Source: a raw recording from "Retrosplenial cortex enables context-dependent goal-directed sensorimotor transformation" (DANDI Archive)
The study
Thirsty head-fixed mice learn to lick for water within 1 s of a 3 ms whisker deflection, rewarded in only one of two alternating background noises; licking after a 10 ms tone is always rewarded. The authors ask how context changes the flow of cortical activity from sensation to movement.

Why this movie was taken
It is one of many recordings, here a calcium-insensitive control: awake mouse PB192, GFP (line inferred). Changes reflect blood, movement or stray light, not calcium. One panel shows left dorsal cortex through the cleared skull, anterior right, lateral up, midline along the bottom; the top right corner is outside the brain and can flicker. Single cells are not resolved. Grey is dF/F minus each pixel's 25th percentile in the clip, -2.3% (black) to +4.4% (white), without haemodynamic, motion or bleaching correction. Each frame averages 15 raw frames at 100 Hz (0.15 s), lightly smoothed; 0 to 29.85 s of a longer session. Pixels 27.8 µm; enlarged 2x. Brown noise throughout (whisker rewarded). Events: 2.9 s whisker deflection, lick ~3.5 s, water; 9.6 s no-stimulus trial, no lick response; 18.4 s no-stimulus trial, lick ~19.0 s, no water; 26.1 s tone, lick ~27.1 s, water. Other movements are not listed.

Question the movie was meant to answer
Without a calcium indicator, does brightness change around stimuli, licks or at other times, and if so where and when?

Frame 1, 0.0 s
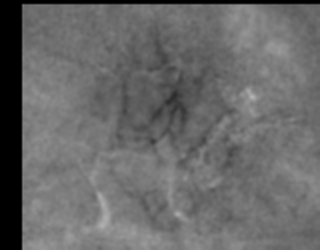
The mouse's left dorsal cortex is at work before the first whisker deflection, with blood probably supplying most of the pattern. Neurons and glia lie beneath a surface network of arteries and of veins draining toward the midline sinus. GFP does not report calcium, but haemoglobin absorbs both its excitation and its emission light, so more blood over a patch of cortex dims it. Normally, active neurons and astrocytes, along with arousal signals, relax arteriolar smooth muscle, and blood volume rises over about a second or more. In other awake mice, whisking, licking and postural shifts also drive this response, and they can move the brain slightly.

The experiment asks how much whisker input, licking, water and unprompted behaviour alter this non-calcium light.

Now a branching set of vessels in central-lateral cortex is darker than its own low baseline, and the tissue around it is dimmer than neighbouring cortex, which fits locally raised blood volume, probably dilated arterioles. Vessels running toward the midline are brighter than their baseline, perhaps veins holding less absorbing blood. Paired light and dark vessel edges farther anterior suggest slight brain displacement. No listed event precedes this within the clip, so the pattern may be left over from earlier behaviour or be spontaneous; one frame cannot say which.

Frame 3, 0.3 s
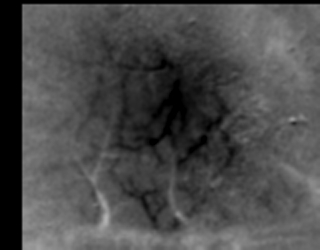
Blood volume is probably rising quickly in central-lateral cortex as arterioles dilate. The branching vessels darken and look thicker over 0.3 s, more vessels toward the midline join them, and the tissue between them dims more diffusely, as expected if small vessels within the cortex are filling too. The vessels running to the midline stay above their baseline, which suits veins: in other awake mice, arterioles dilate well before veins do.

Paired light and dark edges appear in anterior cortex halfway through, then soften while the dimming keeps deepening. The brain therefore probably shifted briefly, perhaps with a body movement, but displacement alone does not explain the sustained loss of light. A focus change could still sharpen the vessels.

The response is growing, so it is not a fading remnant of earlier behaviour, although its trigger may predate the clip. The whisker deflection is still 2.6 s away and cannot be the cause.

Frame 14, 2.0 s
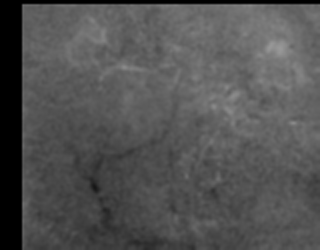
Arterioles in central-lateral cortex are probably regaining tone, and the blood that filled them is moving on into veins. The dimming deepens to about 0.6 s, then lifts quickly: the branching vessels thin from 0.9 s and are only faint by 2.0 s. Lateral cortex recovers first, with one lateral vessel ending brighter than its baseline, while tissue nearer the midline stays dim longer.

The posterior vessel draining toward the midline does the opposite. It dims with the rest of the field but still stands out bright against its surroundings until about 0.8 s, loses that contrast by 1.2-1.4 s and is darker than the neighbouring tissue by 2.0 s, and the midline strip dims too. This delay supports the earlier reading of it as a vein, although flow itself is not measured.

Paired light and dark edges spread across the cortex at 0.6 s and mostly soften by 0.9 s, so the brain probably moved and exaggerated the peak. The slower recovery and vein reversal fit blood better. This whole cycle precedes the whisker deflection, so unprompted physiology alone can change GFP light by a couple of percent.

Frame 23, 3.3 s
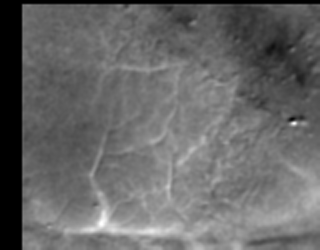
Blood is still leaving central cortex when the mouse suddenly moves, probably preparing to lick. From 2.0 s central tissue slowly brightens, and the branch feeding the posterior vein loses its darkness by 2.4 s, while the trunk stays dark until it weakens at 3.0 s. Upstream branches clearing before the trunk fit venous drainage. This began before the 2.9 s whisker deflection, and the 3.0 s frame shows no abrupt step.

By 3.3 s the veins and posterior midline sinus flip to bright, while anterior-lateral cortex dims. Neurovascular dilation normally takes longer to build and would darken vessels that fill. A strong light-dark pair and fine edges in anterior cortex instead point to brain displacement, perhaps with tilt or defocus. Bracing may also squeeze blood from veins: in other awake mice, abdominal contraction raises intracranial pressure and shifts the brain.

The lick is listed only at ~3.5 s, so whisking, jaw or body movement probably came first. Such a change could pass for a sensory-to-motor calcium response.

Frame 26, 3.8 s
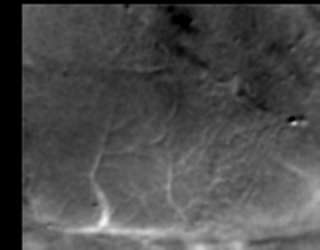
Blood volume is probably starting to rise across central and lateral cortex while the mouse licks. From 3.3 to 3.8 s the central tissue dims at every step and its bright vessels sink into it, while an oblique vessel in anterior-lateral cortex darkens and sharpens, as a dilating artery would. This steady course, 0.4-0.9 s after the whisker deflection, suits early arteriolar dilation. The deflection, arousal and the movement could each drive it; water probably came too recently to have started it.

The posterior vein and midline sinus behave differently: they fade by 3.6 s and brighten again at 3.8 s, just as paired light and dark edges return along central-lateral vessels. That quick reversal supports the earlier reading of brain displacement or pressure on veins, probably as the body or jaw moves, over slow drainage. The broad anterior-lateral patch also partly recovers, so it was probably largely movement-related. Tilt or defocus may still contribute to the central dimming.

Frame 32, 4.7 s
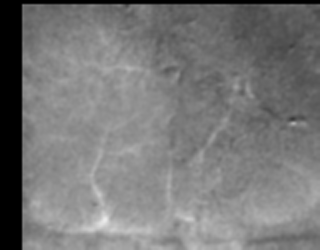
Light returns to posterior and lateral cortex by about 2% within 0.6 s, faster and more evenly than arteriolar narrowing alone should allow, so the mouse's continued licking or bracing probably pushes blood out of the tissue or shifts the brain. Dimming deepens until about 4.1 s, mainly in central-lateral cortex, then reverses by 4.2 s. Posterior-lateral tissue leads, and anterior-lateral cortex lags; its dark oblique vessel fades only as that patch recovers, so the vessel may owe more to movement than to dilation.

The posterior vein keeps nearly the same light from 4.2 to 4.7 s and stands out less only because the tissue around it brightens, while the midline sinus does lose light. Refilling of the vein is therefore not needed. A posterior-lateral vessel changes from paired light and dark edges to a mostly single bright line, which suggests the brain is partly settling back.

A central oblique artery behaves differently: brighter than its neighbours at 3.3 s, it is slightly darker than them by 4.7 s, so local dilation probably continues beneath the brightening field. This reversal, 1.3 s after the whisker deflection, means movement, body-wide blood shifts or refocusing shape the response as much as local tone. The late brightening after water could mimic a reward-related calcium signal.

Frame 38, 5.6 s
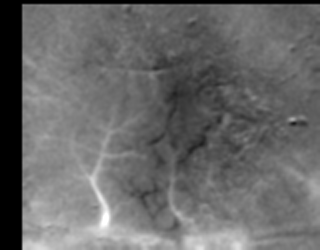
Arterioles in central cortex are probably dilating while the medial veins stay emptied. Until about 5.0 s posterior, central and medial tissue and the veins brighten together, the field gaining about 2% since 4.1 s. That breadth suggests a common cause, such as sustained effort pushing out blood, or refocusing, more than local narrowing. The oblique central artery is already slightly darker than its neighbours at 5.0 s, has dark edges by 5.3 s and is largely dark by 5.6 s, when branching vessels and the tissue between them dim together. A separate oblique vessel just anterior to it, bright at 5.0 s, fades over the same time. The sequence resembles the cycle before the whisker deflection, so a slow vasomotor rhythm or repeated movement could explain it as well as a delayed response to whisker, licking or water.

The posterior vein stays bright, consistent with arteries filling first. Paired edges at an anterior spot swap sides by 5.4 s, so the brain probably shifted, and displacement or refocusing may exaggerate the rapid dimming. Anterior-lateral cortex darkens, then recovers as central cortex dims, so one uniform blood change cannot explain both.

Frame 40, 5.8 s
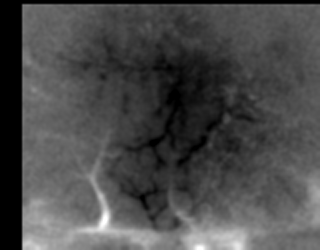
Arterioles across central cortex are probably dilating together, and the smaller vessels they feed are filling. Within 0.3 s the separate dark segments join into one continuous, thicker network reaching from lateral cortex almost to the midline. Its linked loops suit surface arterioles, which in mouse cortex interconnect where middle and anterior cerebral territories meet. The lateral vessel loses its bright line and turns dark, and the tissue between vessels dims broadly.

The anterior spot's paired edges vanish by 5.8 s and the fine ripples nearby soften as the dimming deepens. The brain is therefore probably settling back toward its usual position, so displacement accounts for less of this dimming than I suggested at 5.6 s, although refocusing could still contribute.

The posterior vein's trunk stays bright while its upstream branches fade, perhaps because blood is reaching small veins first or because dimmer tissue masks them. Whisker, licking, water or spontaneous vasomotion remain possible triggers.

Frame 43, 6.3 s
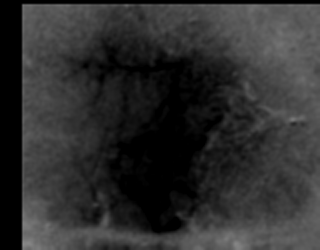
Blood is probably spreading from the dilated arterioles into the small vessels of central cortex and starting to reach the veins. The dark network thickens by 6.0 s, the islands of tissue between its loops go dark by 6.2 s, and by 6.3 s most of the medial-central region sits at the display floor, so its true depth and vessel widths cannot be judged. Posterior cortex dims by about 1% and anterior-lateral cortex brightens slightly, which suggests local control of vessel tone as well as any body-wide pressure change.

The posterior vein loses its brightness at every step, more than 3% in 0.45 s, and by 6.3 s only a short stretch beside the dimming midline sinus still stands out. Upstream segments fading before the outlet fit venous filling after arterial filling, as in the first cycle, but the speed suggests that pressure on the veins is also easing.

Paired edges and ripples return in anterior cortex at 6.0 s, peak at 6.2 s and soften by 6.3 s, so the settling I suggested at 5.8 s did not last. Dimming continues as they weaken, so displacement is not its main cause. Its trigger remains unresolved.

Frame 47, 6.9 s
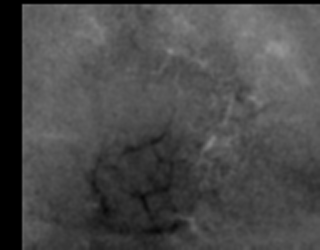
Lateral arterioles are probably regaining tone first as blood lingers in medial vessels, repeating the order of the first cycle. The lateral vessel fades by 6.5 s and has nearly gone by 6.8 s, and the tissue around it brightens. Medial-central cortex lags: its saturated patch breaks up into dark branches by 6.8 s and thin loops by 6.9 s, with the tissue inside them still dim.

The posterior vein and the midline sinus are both already below their baselines and stay low while the tissue brightens. By 6.9 s the vein trunk and the sinus therefore stand out dark together, without a clear order between them. That fits veins holding the drained blood, although easing pressure on them would also refill them.

Recovery within about 0.6 s is fast for vessel tone alone. A bright edge flares along anterior-lateral cortex at 6.6 s and softens by 6.8 s, leaving a bright oblique vessel beside the oblique artery, so a brain shift or refocusing probably contributes. No listed event falls here, so these large GFP swings also occur well after the lick.

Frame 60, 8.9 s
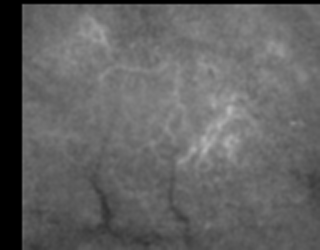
Central arterioles have probably regained tone, and blood now sits mainly in the medial veins. The dark loops in medial-central cortex fade by 7.5 s as the tissue brightens. By 8.9 s fine central and lateral branches and the oblique anterior-central vessels are brighter than baseline, as narrowed arterioles would be, while two vessels running to the midline are dark.

The path was not smooth. The posterior vein loses its darkness by 7.5 s and has a short bright stretch at 7.8 s, so the drainage I described at 6.9 s did not simply continue. By 8.2 s that vein and the second, more anterior one are dark and nearly all central cortex dims together, without the thick arterial network seen at 6.3 s. Veins refilling as intracranial pressure eases after an unlisted movement could explain this, with refocusing also possible. Tissue brightens again by 8.9 s while the veins stay dark, resembling the state at 2.0 s. All this precedes the 9.6 s no-stimulus trial.

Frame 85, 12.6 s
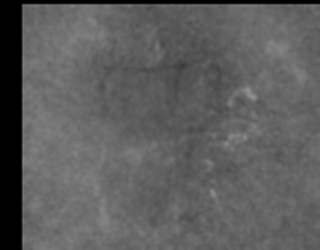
Central-lateral arterioles are probably starting to dilate again, after abrupt movements emptied the medial veins. Until 10.1 s both veins stay dark while much of the cortex dims and central-lateral vessel segments darken, so blood volume was probably rising already. From 10.5 s anterior-lateral cortex dims, and by 10.8 s both veins and the midline sinus have flipped to bright and one anterior spot shows paired light and dark edges. That combination closely resembles 3.3 s, and again fits a brain shift plus venous squeezing from body bracing, with tilt or defocus possible. At 11.1 s the edges swap sides and the veins and anterior-lateral cortex nearly return, but at 11.3 s both change again. The mouse therefore probably makes two efforts with a rebound between. Anterior-lateral cortex has recovered by about 11.6 s, and the veins stand out little after that.

No stimulus was given and no lick response followed at 9.6 s, so neither is needed for this pattern. This weakens my 3.3 s link to lick preparation, although a later, unlisted lick is possible.

Cortex is evenly bright at 12.0 s; by 12.6 s the central-lateral branches and the tissue between them have dimmed, and the oblique artery has lost its brightness against its neighbours. The posterior vein stays faintly bright, consistent with arteries filling first. The movement or slow vasomotion could drive this.

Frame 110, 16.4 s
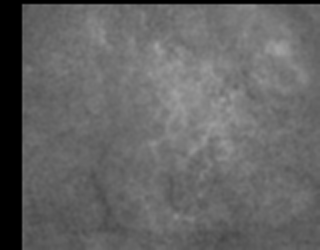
The mouse probably braces or moves again, squeezing blood from the medial veins, which then refill as it relaxes. By 13.2 s the central-lateral arteries have lost their darkness, so the dilation I suggested at 12.6 s was brief at most. At 13.8 s the posterior vein, a second vein and the midline sinus are bright, anterior-lateral cortex is dark and paired edges mark one anterior spot, as at 3.3 and 10.8 s. Those edges swap sides by 14.4 s, suggesting the brain rebounds or shifts back. The anterior-lateral dimming has already gone while the veins stay bright, which suits quick displacement or defocus plus slower venous refilling.

The veins fade by 15.2 s. Medial-central tissue dims diffusely at 15.8 s without an arterial network, perhaps as small vessels fill, then brightens by 16.4 s as both veins darken, again resembling 2.0 and 8.9 s.

No listed event falls here, so unlisted movement remains the likeliest trigger; the uneven gaps between these episodes argue against a fixed vasomotor rhythm driving them.

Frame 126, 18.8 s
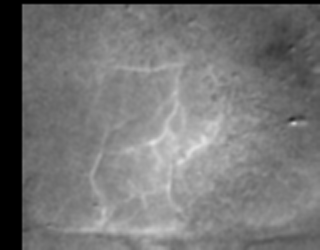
Central arterioles probably stay narrowed for about two seconds, until the mouse moves shortly before its lick. From 16.8 to 18.3 s the oblique vessel and the linked loops that were dark at 6.3 s stay brighter than baseline, although the network weakens around 17.6 s. The tissue between them brightens again by 18.3 s, so small vessels probably hold less blood too. The medial veins, still dark at 16.8 s, fade by 17.6 s, consistent with reduced inflow as they drain.

By 18.8 s both veins and the midline sinus flip to bright, anterior-lateral cortex darkens and the anterior spot shows paired edges, faintly begun at 18.3 s. This again fits a brain shift with venous squeezing, and tilt or defocus may also sharpen the arterioles.

No stimulus was given, and the lick is listed at ~19.0 s. As at 3.3 s, the pattern leads a lick by about 0.2 s, which partly restores the link to lick preparation I weakened at 12.6 s; the 10.8 and 13.8 s episodes show it is not specific to listed licks.

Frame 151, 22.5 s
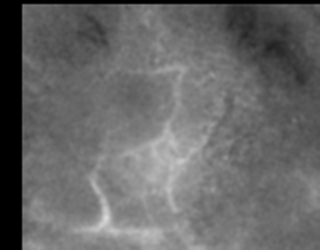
Central arterioles probably dilate weakly and briefly after the mouse's movement and lick, then narrow again, while posterior-lateral cortex fills with blood. By 19.4 s the veins and sinus fade and the oblique artery loses the brightness it had against its neighbours. It is slightly darker than them near 20 s, when the brain has largely settled, and brighter again from 21.0 s as the central loops and tissue brighten. A second oblique vessel, running just anterior to this artery, turns dark by 19.4 s and is dark again from 21.3 s; it may be a vein filling. No frame here repeats the large dimming seen 2-3 s after the first lick, so an unrewarded lick need not produce it; whisker input, water or prolonged licking might, but one trial cannot tell.

Posterior-lateral cortex dims gradually from about 20.5 s and shows dark vessel branches by 21.9 s, which suggests local arterial dilation.

At 22.2 s the anterior spot shows paired edges, and by 22.4 s the posterior vein and sinus flip to bright and anterior-lateral cortex darkens without a listed event, so the mouse probably braces or moves again. The edges have gone by 22.5 s while the veins are still bright, so the quick displacement ends before the veins refill.

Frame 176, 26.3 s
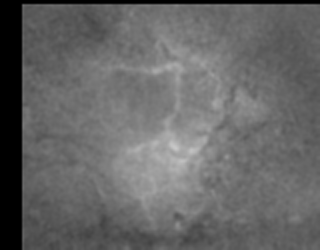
Central arterioles probably narrow again while absorbing blood gathers around the midline, and all of this is in place before the tone at 26.1 s. The brace-like episode ends quickly: the anterior spot's paired edges reverse at 22.7 s, as if the brain rebounds, and by 23.1 s anterior-lateral cortex has recovered and the posterior vein and sinus have lost most of their brightness. The oblique artery is slightly darker than its neighbours by 23.7 s, as after the earlier episodes, so a weak dilation may follow the movement. Both medial veins brighten weakly again at 23.7 s, then fade. The dark posterior-lateral branches also clear, so any dilation there was short-lived.

From 24.3 to 25.6 s the oblique artery, the central loops and medial-central tissue brighten while the midline strip turns dark, resembling 2.0 and 16.4 s and fitting venous filling. The second oblique vessel, just anterior to the artery, stays dark beside it, so the light and dark pair here is probably two vessels in opposite states rather than a shift of the brain.

By 26.3 s, 0.2 s after the tone, these contrasts soften and anterior-lateral cortex dims slightly. That is too soon for a typical blood response; movement, possibly startle or lick preparation, is likelier, but one weak change cannot establish a link to the tone.

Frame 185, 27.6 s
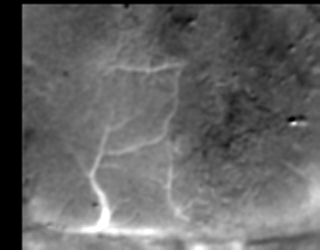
The mouse probably braces soon after the tone and holds that effort into licking, squeezing blood from its medial veins. By 26.4 s, 0.3 s after the tone and 0.7 s before the listed lick, the posterior vein and sinus brighten and anterior-lateral cortex dims, so the weak change at 26.3 s was probably the onset. By 27.0 s a second vein is bright and the anterior spot shows paired edges, suggesting that brain displacement joins venous emptying as the lick nears.

The veins keep brightening to 27.6 s, while anterior-lateral cortex partly recovers and dimming reaches anterior-central cortex. Medial-central tissue loses its brightness, and the oblique artery becomes darker than its neighbours between 27.3 and 27.6 s, about 0.2-0.5 s after the lick, perhaps as it begins to dilate, although ripples there mean displacement or defocus also contributes. Bright segments that run into the posterior vein lie about 0.1 mm beside the arterial loop seen earlier; they may be a venous tributary or a displaced edge of the artery. The sequence resembles 3.3 and 18.8 s and could mimic a calcium response spreading from tone to lick.

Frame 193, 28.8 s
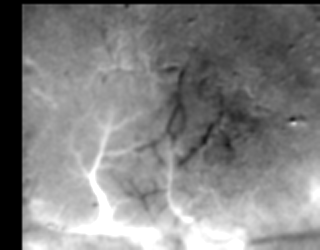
Arterioles in central cortex are probably dilating while the medial veins stay emptied, so different vessels change in opposite directions. The oblique artery is clearly dark by 28.1 s and extends by 28.4 s. The central loop and the vessel lateral to it turn from bright to dark by 28.7 s, and fine branches between the two veins darken too. This stepwise spread suits active dilation better than one brain shift, although fleeting bright edges near 28.4 s and changing paired edges show that movement also contributes.

Both veins and the midline sinus reach the display ceiling by 28.1 s and again at 28.8 s, and posterior tissue gains nearly 2%, perhaps from sustained bracing. Because the central loop darkens while the posterior vein stays bright, it is probably arterial.

The artery's darkening relative to its neighbours, already present at 27.6 s, deepens steadily to 28.8 s, about 1.7 s after the lick. Together with the broad brightening it repeats the sequence from 4.2 to 5.6 s, after the other rewarded lick, so tone, water or continued licking could drive it, but the first cycle needed none of these.

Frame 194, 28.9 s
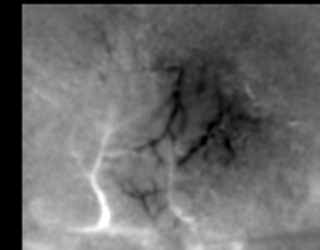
The mouse probably eases its brace here, letting blood back into the medial veins while central arterioles stay dilated. Within 0.15 s the posterior vein and its side branches lose brightness and the midline sinus fades sharply. The anterior spot's paired edges vanish and the anterior-lateral dimming evens out, so the brain is probably settling back.

The arterial network does not fade with that movement. The oblique artery, the central loop and the branches between the two veins darken and join up, the lateral vessel's light edge gives way to dark, and the surrounding central-lateral tissue dims, as if smaller vessels are filling. This strengthens the dilation reading at 28.8 s, although vessel tone alone rarely changes this fast, so returning pressure or refocusing probably sharpens the step. Anterior-medial cortex also loses light, probably for those reasons.

The state closely matches 5.8 s, at a similar delay after the other rewarded stimulus, but two trials cannot separate water, licking and posture.

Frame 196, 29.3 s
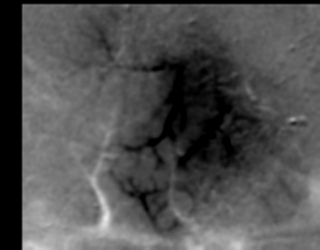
Arterioles across central cortex probably keep dilating, and the small vessels they feed are filling. The loop, the oblique artery and the branches between the two veins darken and thicken at each step. The network also extends posteriorly through a connecting vessel into posterior-lateral branches, and the surrounding tissue dims, most strongly in central-lateral cortex. The darkest parts reach the display floor, so their apparent widths are exaggerated.

The medial veins follow a different course. The posterior vein loses about a third of its brightness and the midline sinus about half by 29.1 s, then both nearly hold while the arteries go on darkening. This fits a quick release of pressure on the veins alongside slower arterial dilation, although refilling from the tissue could contribute.

The anterior spot's paired edges return by 29.1 s with their sides swapped and persist, so the brain overshoots rather than settling as I described at 28.9 s; displacement may sharpen the vessels. The sequence repeats 6.0-6.2 s, about 3 s after the other rewarded stimulus, again without separating water, licking and posture.

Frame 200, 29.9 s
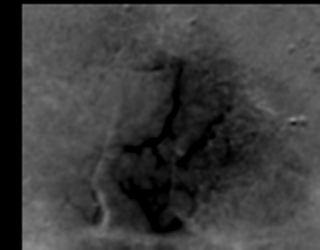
The wave of dilation is probably moving toward the midline: lateral arterioles regain tone while medial ones still fill. From 29.4 s the lateral branches fade, the vessel joining the loop to them breaks up, and the loop and central-lateral dimming shrink. Meanwhile the branches between the medial veins thicken and merge into a patch at the display floor, and a small branching vessel beside the posterior vein darkens, probably another arteriole.

The posterior vein and sinus drop sharply by 29.4 s, recover briefly at 29.6 s, when paired edges and ripples peak, then fall below their baselines by 29.9 s as the ripples soften. Easing pressure probably refills them, interrupted by one more movement, though blood arriving from the tissue could contribute. The whole field also dims slightly, so refocusing or stray light may play a part.

This repeats the lateral-first recovery of 6.5 s. Without calcium signals, GFP light therefore changes by several percent, after rewarded licks and also at unlisted moments; these few trials cannot isolate reward, licking or posture.

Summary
Blood is probably the main modulator of light from this GFP-labelled cortex: haemoglobin absorbs excitation and emission, so filling vessels dim it. Three changes seem to overlap. Medial veins brighten abruptly while anterior-lateral cortex dims, near 3.3, 10.8, 13.8, 18.8, 22.4 and 26.4-28.8 s, each time with paired edges that show brain displacement. Body bracing probably squeezes the veins; in other awake mice, large draining veins also lose blood early in locomotion (PMC11931294). Second, after the two rewarded licks much of the field then brightens by up to 2%, peaking near 5.0 and 28.5 s. Third, central arterioles probably dilate. The arterial network is strongly dark at 0.3-0.6, 5.6-6.3 and 28.7-29.9 s, and the oblique artery also dims weakly against its neighbours 1-2 s after each short brace. Lateral parts recover before medial ones (6.5-6.9 s, beginning at 29.9 s). Medial veins are darker than their surroundings while arteries are brighter near 8.9 s, with weaker versions at 2.0 and 16.4 s, as expected if blood drains from artery to vein. Neither vessel diameter, flow nor posture was measured, so these causes are inferred.

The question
Yes: brightness changes by several percent without a calcium indicator, both around events and elsewhere. This is clear. Medial veins and anterior-lateral cortex change near all three licks, within 0.4 s of the whisker deflection and tone (3.3 and 26.4 s) and before an unstimulated lick (18.8 s). Whisker cortex shows no separate focal step in the first 0.3 s after the deflection. The field brightens about 1.5 s after both rewarded licks and central cortex dims strongly 2-3 s after them (6.3 and 29.3 s), but not after the unrewarded one. Changes also occur without listed licks (0.3, 10.8, 13.8 and 22.4 s). The cause is only partly answered: the brace-like state lasts about 2 s around rewarded licks and 1 s or less otherwise, so longer movement could explain the difference. In a second GFP-labelled mouse, central cortex dims about 2 s after two unrewarded licks, so water is not required. Other movements are unlisted, and blood, displacement, focus and stray light cannot be fully separated.

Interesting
1. Veins and arteries differ in opposite directions from their surroundings (8.9, 28.8 s), although both also rise and fall with the whole field. Bracing may empty veins through intracranial pressure, independently of local neurons. I am moderately confident. Abdominal muscle recordings, pressure measurements and two-photon vein diameters, with gentle passive abdominal compression, would test it.

2. Arterial dimming follows every brace-like episode, weak after short ones and strong after the two long ones. Movement, more than reward, may therefore set its size; in other awake mice even brief body motions raise cortical blood volume (PMC8802326). Confidence is moderate: there are six episodes, and the trigger of the 0.3-0.6 s cycle lies outside the clip. Averaging many trials by lick and movement duration, with omitted and unexpected water, would help.

3. Dilation is concentrated in central cortex, and medial branches keep filling as lateral ones recover (6.5-6.9, 29.9 s). Middle and anterior cerebral territories may differ in timing, or a conducted signal may cross their connections. I trust the order more than the cause, since movement distorts the speed. Haemoglobin-sensitive reflectance imaging with vessel-resolved diameters, after motion correction, would test it.

